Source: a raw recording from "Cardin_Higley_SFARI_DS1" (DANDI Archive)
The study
MeCP2 regulates gene expression; its loss causes Rett syndrome and its excess causes MECP2 duplication syndrome. The collection compares large-scale neocortical activity in awake, head-fixed control, MeCP2 knock-down and MeCP2 overexpression mice.

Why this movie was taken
It is one of many recordings, an excerpt from control male mouse 101, not chosen for its content and possibly uneventful. Both hemispheres of dorsal neocortex are seen from above; the picture may be rotated or mirrored. GCaMP brightens with pooled neural activity, many cells per pixel; the authors corrected for blood flow. Left: fluorescence, fixed contrast, gamma 0.7. Right: dF/F against each pixel's clip mean, smoothed, from -3.4% (black) to +7.9% (white), so no change is dark grey. Midline and rear-vein changes are likely residual blood signal; mottling is noise. The clip runs 0 to 59.7 s in 200 frames, 0.3 s apart, each averaging 3 raw frames; only every 4th image line was used, enlarged by interpolation. No motion or bleaching correction was added. Scale not recorded. No stimulus is listed. In 2 s means, the wheel turned at about 16-20 s (up to 8 cm/s) and 34-44 s (up to 26 cm/s); face movement was highest at 4-6 s, and raised at 16-20 s and about 34-42 s.

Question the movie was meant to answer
Does cortical fluorescence change over the minute, where and when, and does any change accompany running or face movement?

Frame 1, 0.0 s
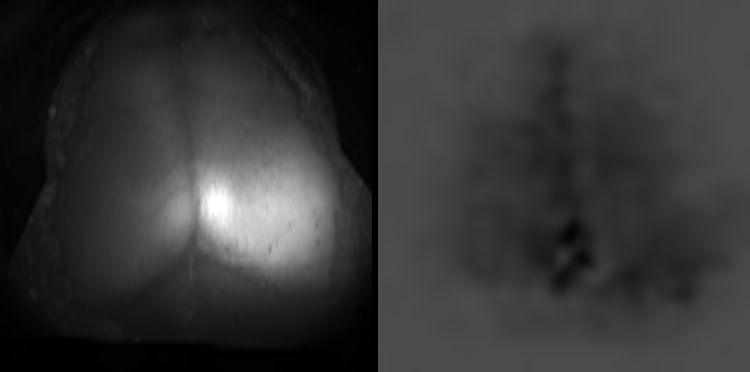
The dorsal neocortex of an awake mouse is seen whole here, with the two hemispheres meeting at the midline under the superior sagittal sinus. Frontal and motor areas lie toward the narrow end, somatosensory areas at mid-length, and retrosplenial and visual areas toward the rear, where the veins converge. Calcium enters neurons when they spike or receive strong synaptic input, and GCaMP reports it, so each pixel pools cell bodies, dendrites and axons from many cells. In other work, cholinergic and noradrenergic axons across dorsal cortex become active together with whisking and walking (PMC10238096), but running does not depolarise every area: voltage imaging found depolarisation in limb motor cortex and hyperpolarisation in barrel cortex (PMC5883328). Callosal and shared subcortical inputs probably help keep the hemispheres in step. The recording asks whether this control cortex shows such shifts around two running bouts and the face movements.

At the start the wheel is still and face movement is low, and both hemispheres sit about 1% below their one-minute mean, fairly evenly, with no area standing out as active. That mean includes the running bouts, so a negative value at rest need not mean unusually low activity, and one frame cannot show a trend. The deepest drop follows the midline and the rear venous confluence, so it is probably residual blood signal. One posterior hemisphere is far brighter in raw fluorescence but not in dF/F, which points to uneven indicator expression or illumination rather than greater firing.

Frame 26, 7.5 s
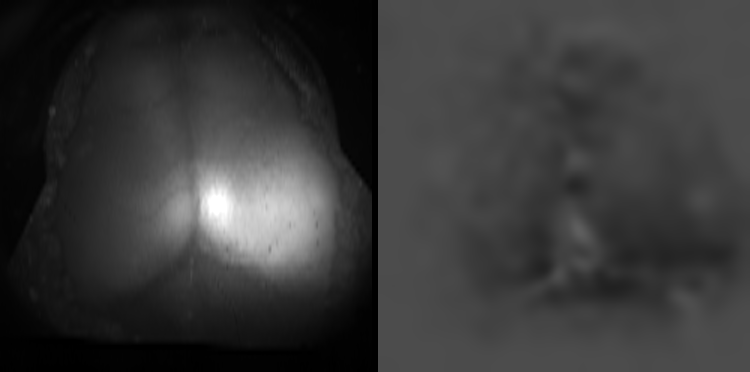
Both hemispheres dip together twice and recover while the mouse stands still, so this cortex fluctuates globally without running. The low signal at the start returned almost to the mean by about 0.9 s, so it was a passing phase. Fluorescence then fell from frontal through posterior cortex on both sides to about 2% below the mean at 2.1 s, half recovered by 2.7 s, and fell again to about 2% below at 3.6-3.9 s.

From that second trough cortex rose about 1.5% by 4.5 s, just as the strongest face movement of the minute was reported (4-6 s, up threefold from the previous 2 s). It sagged again to about 1.3% below the mean near 5.4 s and approached the mean by 6.3 s. Arousal-linked cholinergic and noradrenergic input could have lifted it, as these axons follow whisking as well as walking (PMC10238096), but the rise did not last through the face movement, the first dip had recovered without it, and uncorrected blood volume could contribute to so uniform a change.

Now most of the cortex sits about 0.5-0.7% below its mean, with a weak posterior dip stronger in one hemisphere. The midline and venous confluence flip between brighter and darker out of step with the cortex, which fits vascular signal or slight brain movement rather than local firing.

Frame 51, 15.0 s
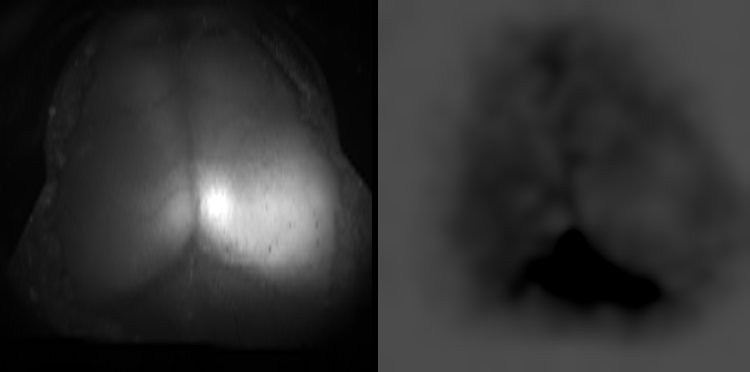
A local activation appears in the brightly expressing hemisphere at rest, before both hemispheres dim together by 15.0 s. At 11.7-12.0 s a posterior band there stays near its mean while the rest of the cortex sinks, and at 12.0 s its lateral end stands out as a small focus about 0.7% above its surroundings. The whole cortex dips to about 1.5% below its mean at 12.3 s and recovers by 12.9 s, when the same focus is still faintly visible. Sensory input to a lateral area, somatosensory or auditory, is a plausible guess, since no running or large face movement is reported.

The later fall takes both hemispheres from about 0.5% to about 1.5% below their mean by 15.0 s, shortly before the first running bout. It is about equal on the two sides, about 1.3%, whether GCaMP is bright or dim. Withdrawal of shared thalamic or neuromodulatory drive could cause it, but so could residual blood absorption, which dims bright and dim tissue by a similar fraction.

The venous confluence darkens from 8.7 s, briefly recovers at 9.3 and 10.5 s, and is at the display floor for much of 12-15 s, finally along the rear edge of both hemispheres. Blood filling the sinuses or slight brain movement probably explains this better than local silencing of neurons. No cortex-wide activation precedes running in these frames.

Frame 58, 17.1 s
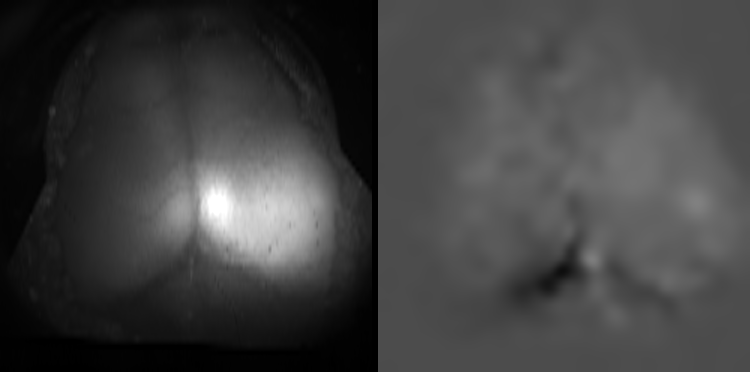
Both hemispheres switch from below to above their mean as the first running bout gets under way, the first rise to accompany locomotion. The cortex stays dim until 16.5 s, then brightens from frontal to posterior areas within about 0.6 s, a swing of roughly 2.4% that ends about 1% above its mean. Such speed fits GCaMP reporting a shared depolarisation. In other work, cholinergic and noradrenergic axons across dorsal cortex rise before and during walking (PMC10238096), which probably contributes here. The 2 s wheel averages cannot show whether cortex or movement led.

The brightly expressing hemisphere is slightly higher, and the small lateral focus seen at rest at 12.0 s returns there at 16.8 s and persists, about 0.8% above its surroundings. Because it also appeared without running, it is not specific to locomotion. Somatosensory input from limbs or whiskers, or auditory input, could drive it, but its area is uncertain.

The midline sinus and rear veins are still dark at 16.5 s, then largely recover as the cortex brightens. That shared reversal means blood displacement or brain movement may explain part of the change. Calcium-insensitive GFP also brightens by about 1% at running onset when blood signal is left uncorrected (PMC12119086), so the neural size remains uncertain.

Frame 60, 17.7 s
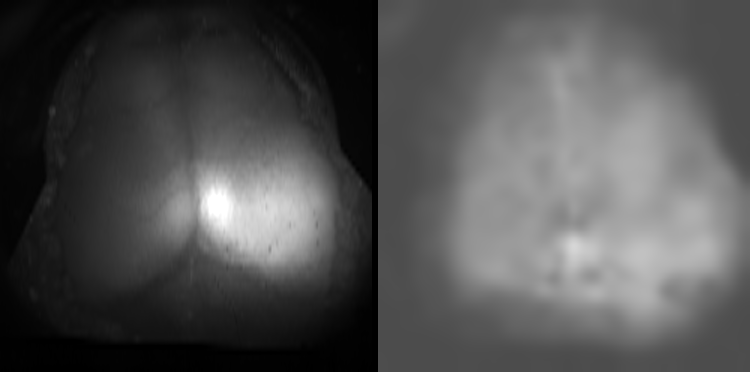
The running-associated activation grows into a cortex-wide event, with both hemispheres climbing from about 1% to roughly 3% above their mean within 0.6 s, the largest rise so far. The brightly expressing hemisphere is ahead at 17.4 s (about 2.4% against 1.5%), then the other nearly catches up, and frontal, middle and posterior areas all take part. So broad a recruitment suggests shared drive, probably neuromodulatory and thalamic input with the arousal of running, rather than one sensory area relaying outward. In other widefield work, self-started walking also begins with a widespread rise (PMC10120783). The lateral focus partly blends into its surroundings, so any local input there is less distinct.

Measured from the preceding low, the two hemispheres rise by the same amount, about 4.3%. Equal rises do not separate neurons from blood, because changing absorption alters bright and dim tissue by a similar fraction. The rear midline becomes the brightest spot, and the dark venous branches largely disappear. That spot sits on the confluence, so vessel or brain movement is a likelier cause than retrosplenial firing, and may also add to the wider rise.

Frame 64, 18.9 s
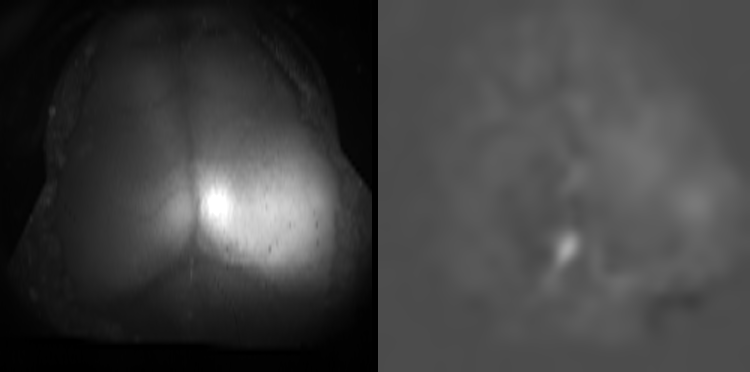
The running-associated activation collapses as the mouse slows, so cortical drive in this bout follows the main burst of movement rather than outlasting it. Mean wheel speed falls from 8 cm/s in the 2 s before 18 s to 2 cm/s in the 2 s after it. Both hemispheres are still 2.5-3% above their mean at 18.0 s, pause near 1.5-2% at 18.3-18.6 s, and reach 0.5-1% by 18.9 s, from frontal to posterior areas. A shared neuromodulatory or thalamic input probably weakened, with GCaMP's calcium release setting part of the decay. Face movement is reported as high as before, so the loss follows the wheel better than the face.

The brightly expressing hemisphere falls least: a broad mid-length region stays slightly raised, and the small lateral focus stands out again as its surroundings dim. Continuing sensory input to a lateral area, somatosensory or auditory, is a plausible guess.

At the venous confluence, bright and dark patches change shape and place from frame to frame while cortex declines, which favours vessel or brain movement there.

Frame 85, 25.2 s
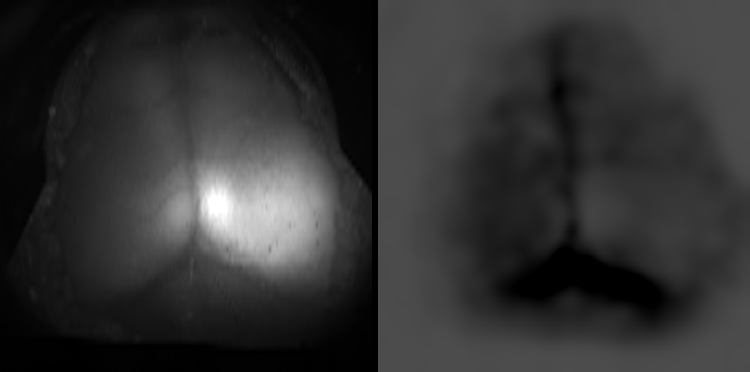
The cortex settles after running, then dims across both hemispheres with the wheel still, repeating the pattern seen at 15.0 s. Activity stays near or slightly above the mean from 19.8 to 24.0 s, with a small rise to about 1% at 21.6 s but no second surge. A weak posterior-lateral brightening in the highly expressing hemisphere lies beside the rear vein, so its neural origin is doubtful. Between 24.3 and 25.2 s, most cortex falls by almost 2%, ending 1-2% below the mean.

The fall is nearly the same size in the two hemispheres. The brightly expressing one only looks spared because it started slightly higher. The dip coincides with strong darkening along the midline sinus and both rear venous branches, so residual blood absorption, perhaps from a slow swing in blood volume, may explain part of it. Withdrawal of shared thalamic or neuromodulatory drive would look equally bilateral, and the frames do not separate the two. The confluence had already darkened at 23.1 s and partly recovered while cortex stayed near its mean, so the vessels can change separately.

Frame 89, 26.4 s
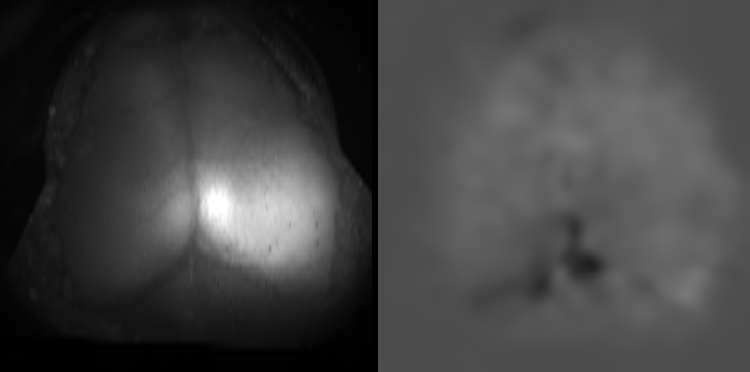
Both hemispheres rebound from the dip and overshoot to about 1% above their mean within 1.2 s, although no running is reported. Frontal and lateral cortex recover first, approaching their mean by 25.5-25.8 s, and medial and posterior areas follow by 26.1 s. A returning shared thalamic or neuromodulatory drive could produce this, as could a spontaneous slow fluctuation. The swing, about 2-2.5%, is similar to the one at the start of the first running bout, so that early rise alone was not specific to locomotion; only the later climb to 3% stands apart.

The two hemispheres regain similar amounts, about 2.5% and 2.2%, as expected of any shared cause, neural or vascular. The rear veins stay dark until 25.8 s and mostly clear by 26.1-26.4 s, after frontal recovery has begun, so vessel clearing cannot be the only cause. A small posterior-lateral bright patch returns beside the rear vein, probably vascular or motion-related.

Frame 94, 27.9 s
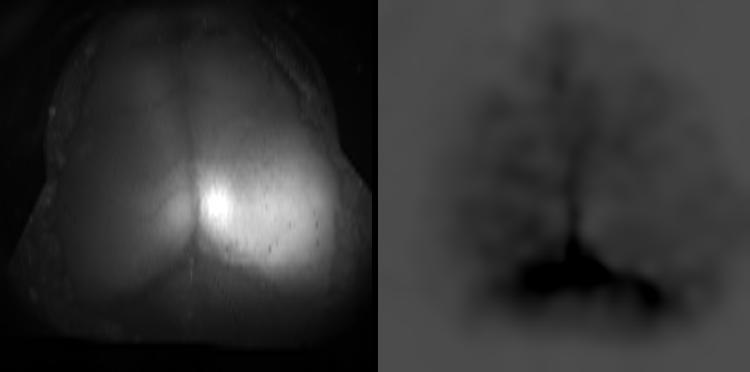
Both hemispheres lose their rebound and dim together again with the wheel still, so the recovery did not settle into a lasting active state. The cortex stays near 1% above its mean until 27.3 s, apart from a brief sag at 27.0 s, then returns to about the mean by 27.6 s. By 27.9 s it is roughly 1-1.5% below, from frontal to posterior areas.

The fall since 27.3 s is similar in the two hemispheres, a little over 2%, and is deepest along the midline sinus and rear veins, where a dark patch at the confluence spreads along both branches in one 0.3 s step. Such an abrupt step is fast for blood flow driven by local activity; a sudden venous pressure change or slight brain movement, perhaps from breathing or posture, is a plausible guess, and could carry part of the cortical dip with it. Withdrawal of shared thalamic or neuromodulatory drive would also dim both sides equally, so the frames do not decide between them. No cortical area drops out separately.

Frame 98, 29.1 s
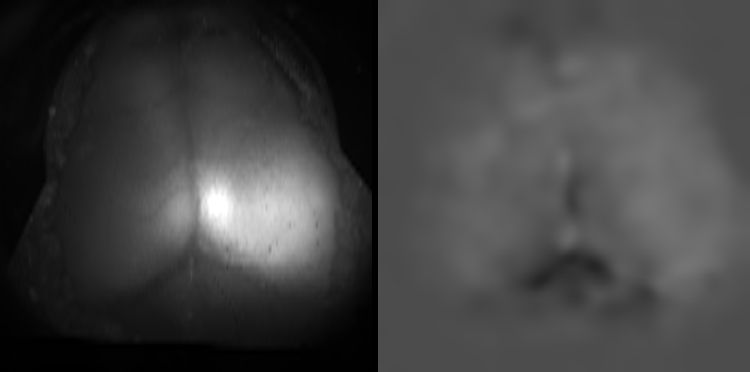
Both hemispheres swing back above their mean with the wheel still, so this cortex repeats its dip-and-rebound without running. The dip holds through 28.2 s, most areas return to about the mean by 28.5 s, and they reach roughly 1% above it by 28.8-29.1 s, up to 1.5% at mid-length in the highly expressing hemisphere. The two dips, about 2.7 s apart, could reflect slow fluctuation in shared thalamic or neuromodulatory drive, though two cycles do not establish a rhythm.

The two hemispheres rise by nearly the same amount, about 1.8-1.9%, so their comparison does not show whether blood or neurons dominate. The timing of the veins is more useful: they stay dark at 28.5 s, after cortex has recovered, and clear mainly over the next two frames. Vascular and cortical signals are thus partly separable, so at least some of this rebound is probably neural.

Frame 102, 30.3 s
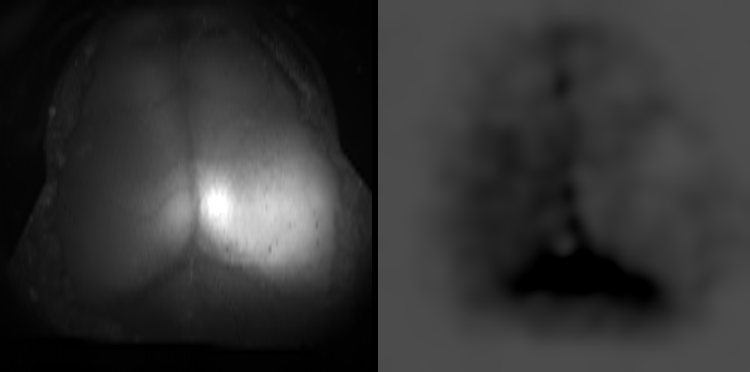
Both hemispheres lose their rebound and dim again with the wheel still, the third such dip in about 5 s. Cortex holds near 1% above its mean until 29.4 s, weakens by 29.7 s, crosses the mean at about 30.0 s, and by 30.3 s is roughly 1.5% below it in the weakly expressing hemisphere and 0.8% below in the other. Intervals of 2.7 and 2.4 s hint at a rhythm, perhaps shared thalamic or neuromodulatory drive, but three cycles are too few to establish one.

The venous confluence changes first: it darkens at 29.4 s while cortex is still high, spreads in patches along both rear branches, then reaches the display floor. That lead suggests incompletely corrected blood signal in part of the dip. The difference between hemispheres adds little to the argument, since both lose about 2% and the dimly expressing frontal cortex loses least. The repetition is fast for ordinary vasomotion, so breathing-linked venous pressure is one guess; heartbeat aliased by the slow sampling is another.

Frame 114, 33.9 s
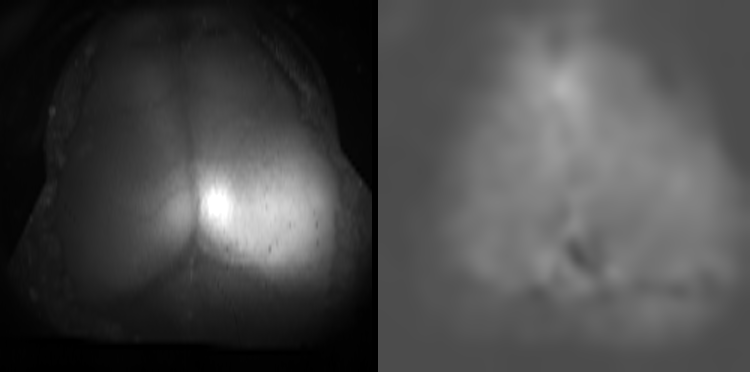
Both hemispheres switch on together at the threshold of the second running bout, climbing from about 0.7-0.9% below their mean at 33.3 s to roughly 2% above it by 33.9 s. Frontal, mid-length and posterior cortex all take part, by similar amounts. Shared neuromodulatory and thalamic drive probably depolarises the cortex as the mouse becomes aroused. Face movement had already risen during 32-34 s while the mean wheel speed was still zero, and running is reported from 34 s, so arousal or facial movement may have begun before the run; the 2 s averages cannot fix the order within this step. The brightest spot, at the frontal midline, could be medial motor cortex or the sinus; the rear veins clear in the same step, so some vascular or movement contribution remains.

Before this, the dip deepened at 30.9-31.2 s to about 1.5-2% and lasted through 31.8 s. Cortex then overshot only slightly, to about 0.3% above its mean in one hemisphere and 0.7% in the brightly expressing one at 32.4 s, before sinking again. That uneven timing and size weakens the 2.4-2.7 s rhythm I suggested.

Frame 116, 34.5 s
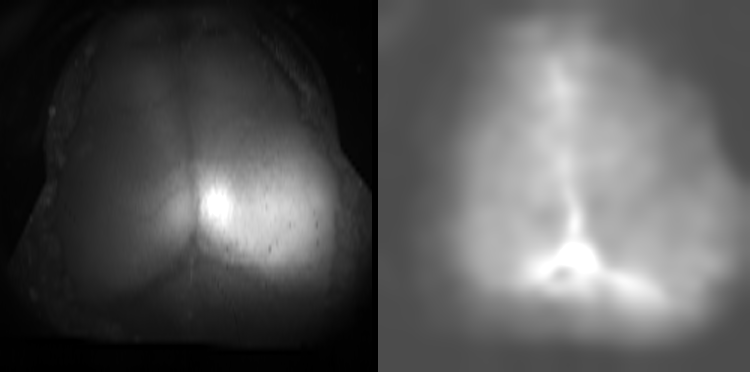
The activation at the second running bout keeps building. Both hemispheres climb from about 2.5% above their mean to just over 3% at 34.2 s and about 4% at 34.5 s, already beyond the first bout's peak. Frontal through posterior cortex rises together, and the increase is similar where GCaMP is bright or dim. This fits many neurons depolarised by shared neuromodulatory and thalamic drive, probably stronger with this more vigorous run, although the 2 s wheel averages cannot match speed to each frame.

The sinus and rear veins follow a different course. The confluence is still partly dark at 34.2 s, then it and both rear branches turn very bright in one 0.3 s step, reaching the display ceiling. Blood leaving these vessels, or brain movement at running onset, explains this better than retrosplenial firing. The frontal midline spot now joins a bright line along the sinus, so a vascular origin is more likely than the medial motor activity I allowed earlier. The same disturbance may inflate the cortical rise.

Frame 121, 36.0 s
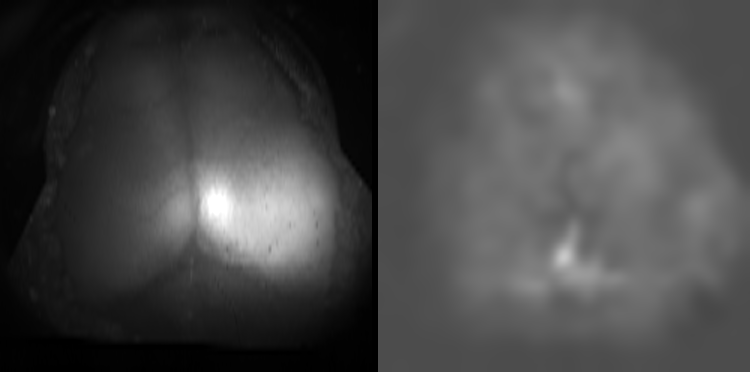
Both hemispheres hold their running-associated activation for just over a second, then lose about half of it in a single step although running and face movement are still reported. Cortex stays roughly 3-4% above its mean from frontal to posterior areas until 35.7 s, then falls to about 1.5% by 36.0 s. Neuromodulatory drive could have eased: in other work noradrenergic axons fire mainly as movement begins whereas cholinergic axons stay active through long bouts (PMC10238096).

Losing about 1-1.5% in 0.3 s is abrupt for withdrawal of such input, however, since those axons take 1-2 s to quieten after movement ends (PMC10238096), and the sinus and rear veins dim in the same step. When the confluence was largest and brightest, at 35.4 s, the weakly expressing hemisphere also rose slightly above the other. Blood displacement or brain movement probably therefore inflated the plateau, making my earlier 4% an upper bound on the neural part. The cortex still above its mean, slightly more in the brightly expressing hemisphere, and the lateral focus that still stands out there are better candidates for continuing neural activity.

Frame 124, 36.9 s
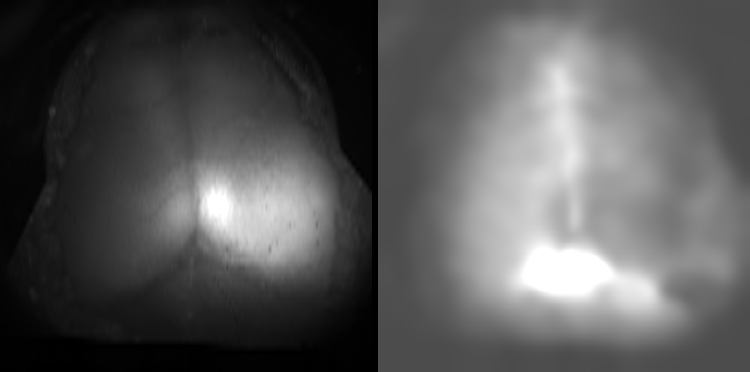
Both hemispheres regain most of the lost signal while running continues, so the collapse at 36.0 s was a momentary interruption of one 0.3 s sample rather than the end of the running response. Cortex climbs from about 1.5% to roughly 2.5% above its mean by 36.3 s and holds near there at 36.6 s. Both hemispheres then step up again, but unequally: the weakly expressing one reaches about 4.2% by 36.9 s, more than 5% in its medial posterior part, whereas the brightly expressing one reaches about 3%, with its lateral cortex near 2.5%.

The second step is probably not all extra firing. It coincides with the sinus brightening along its length and the confluence spreading past the display ceiling, and within the weak hemisphere it is largest beside those vessels rather than where GCaMP is dimmest. Reduced blood absorption or brain movement fits this, and a dark patch at the outer end of one bright rear vein favours movement. The roughly 2-3% rise common to both hemispheres is the safer estimate of sustained neuromodulatory and thalamic activation, though it too may be inflated.

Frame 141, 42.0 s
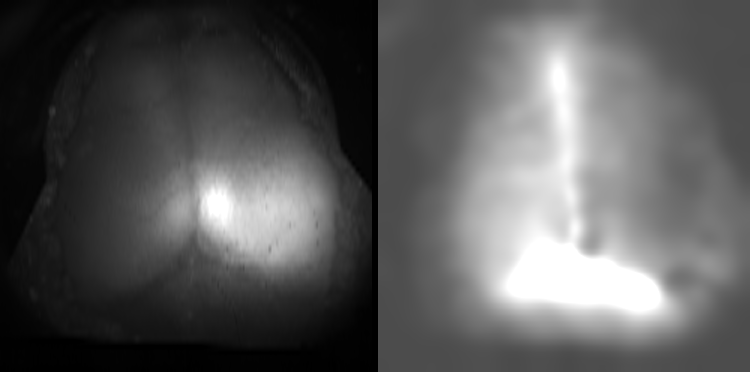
Both hemispheres stay well above their mean through about five more seconds of running, rising and sagging together but by unequal amounts. The weakly expressing hemisphere peaks near 5% at 37.5 s and 39.9 s and is near 4.4% by 42.0 s. The brightly expressing one peaks at about 3.5% at the same moments and is near 2.7% by 42.0 s; only its lateral cortex declines clearly, from 3% to about 1.6%. Sustained shared drive is plausible, since in other work cholinergic axons stay active through prolonged movement (PMC10238096), and face movement remains raised, so its effect cannot be separated from running.

The surplus is not simply greatest where GCaMP is dim. It is largest in the medial posterior part of the weak hemisphere, beside the sinus and the rear veins, which stay beyond the display ceiling, and it falls away toward the opposite lateral edge. Reduced blood absorption beside these vessels is one explanation. A slight sideways displacement of the brain would also lift one flank and lower the other; a very small shift of the image does last through this part of the run, but it looks too small to produce the whole difference. Dark patches beside the sinus and at the outer vein end fit some displacement.

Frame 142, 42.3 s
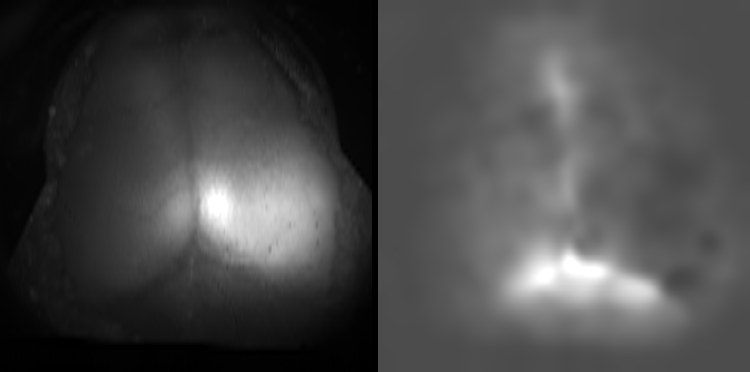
Both hemispheres lose most of their running-associated signal in one 0.3 s step just as the run ends. Mean wheel speed drops from 26 cm/s before 42 s to 3 cm/s over the next 2 s, so the mouse probably stopped or slowed sharply close to this moment. The weakly expressing hemisphere falls from about 4.4% to 1.3% above its mean, and the brightly expressing one from about 2.7% to 0.7%, with its lateral cortex near 0.4%. The two thus lose a similar share of what they had.

Fading arousal and sensory drive probably begin to quieten cortex here, but the step is steep for neurons alone: cholinergic and noradrenergic axons take 1-2 s to quieten after movement ends (PMC10238096), and calcium clearance and indicator decay add delay. The sinus fades along its length and the confluence shrinks into separate bright patches along the rear veins in the same step. Blood returning to these vessels, or the brain settling back as the animal stops, therefore probably accounts for much of it. Dark patches persist beside the outer vein, so any displacement is not fully reversed.

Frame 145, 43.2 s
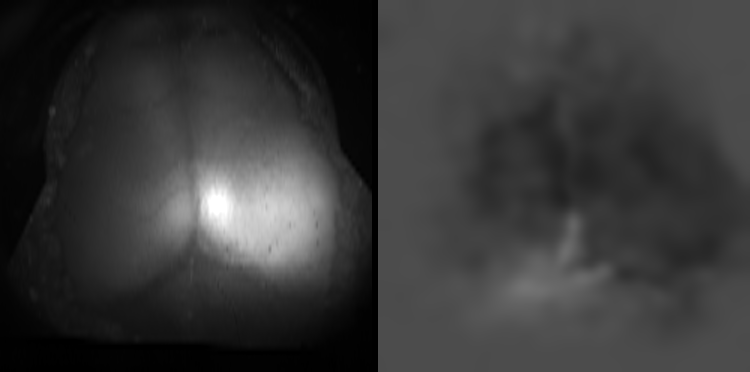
Both hemispheres leave the running-associated state and sink below their one-minute mean as the mouse comes to rest. Cortex is still slightly above its mean at 42.6 s, about 0.5% below it by 42.9 s, and reaches roughly 1-1.5% below it at mid-length by 43.2 s, while frontal cortex falls less.

This slower loss, spread over about a second, probably contains more neural change than the step at 42.3 s. It has the time course expected when cholinergic and noradrenergic axons quieten over 1-2 s after movement ends (PMC10238096), and the confluence and one rear branch stay slightly above their mean instead of darkening as they did in the resting dips. Withdrawal of shared neuromodulatory and thalamic drive is therefore a plausible cause. The smaller frontal fall could mean lingering motor activity, but dim frontal tissue shows smaller changes throughout this recording, so it is weak evidence.

The sinus and rear veins lose most of their brightness at 42.9 s, and the dark patch at the outer vein largely fades by 43.2 s. Returning blood or the brain settling back therefore still contributes.

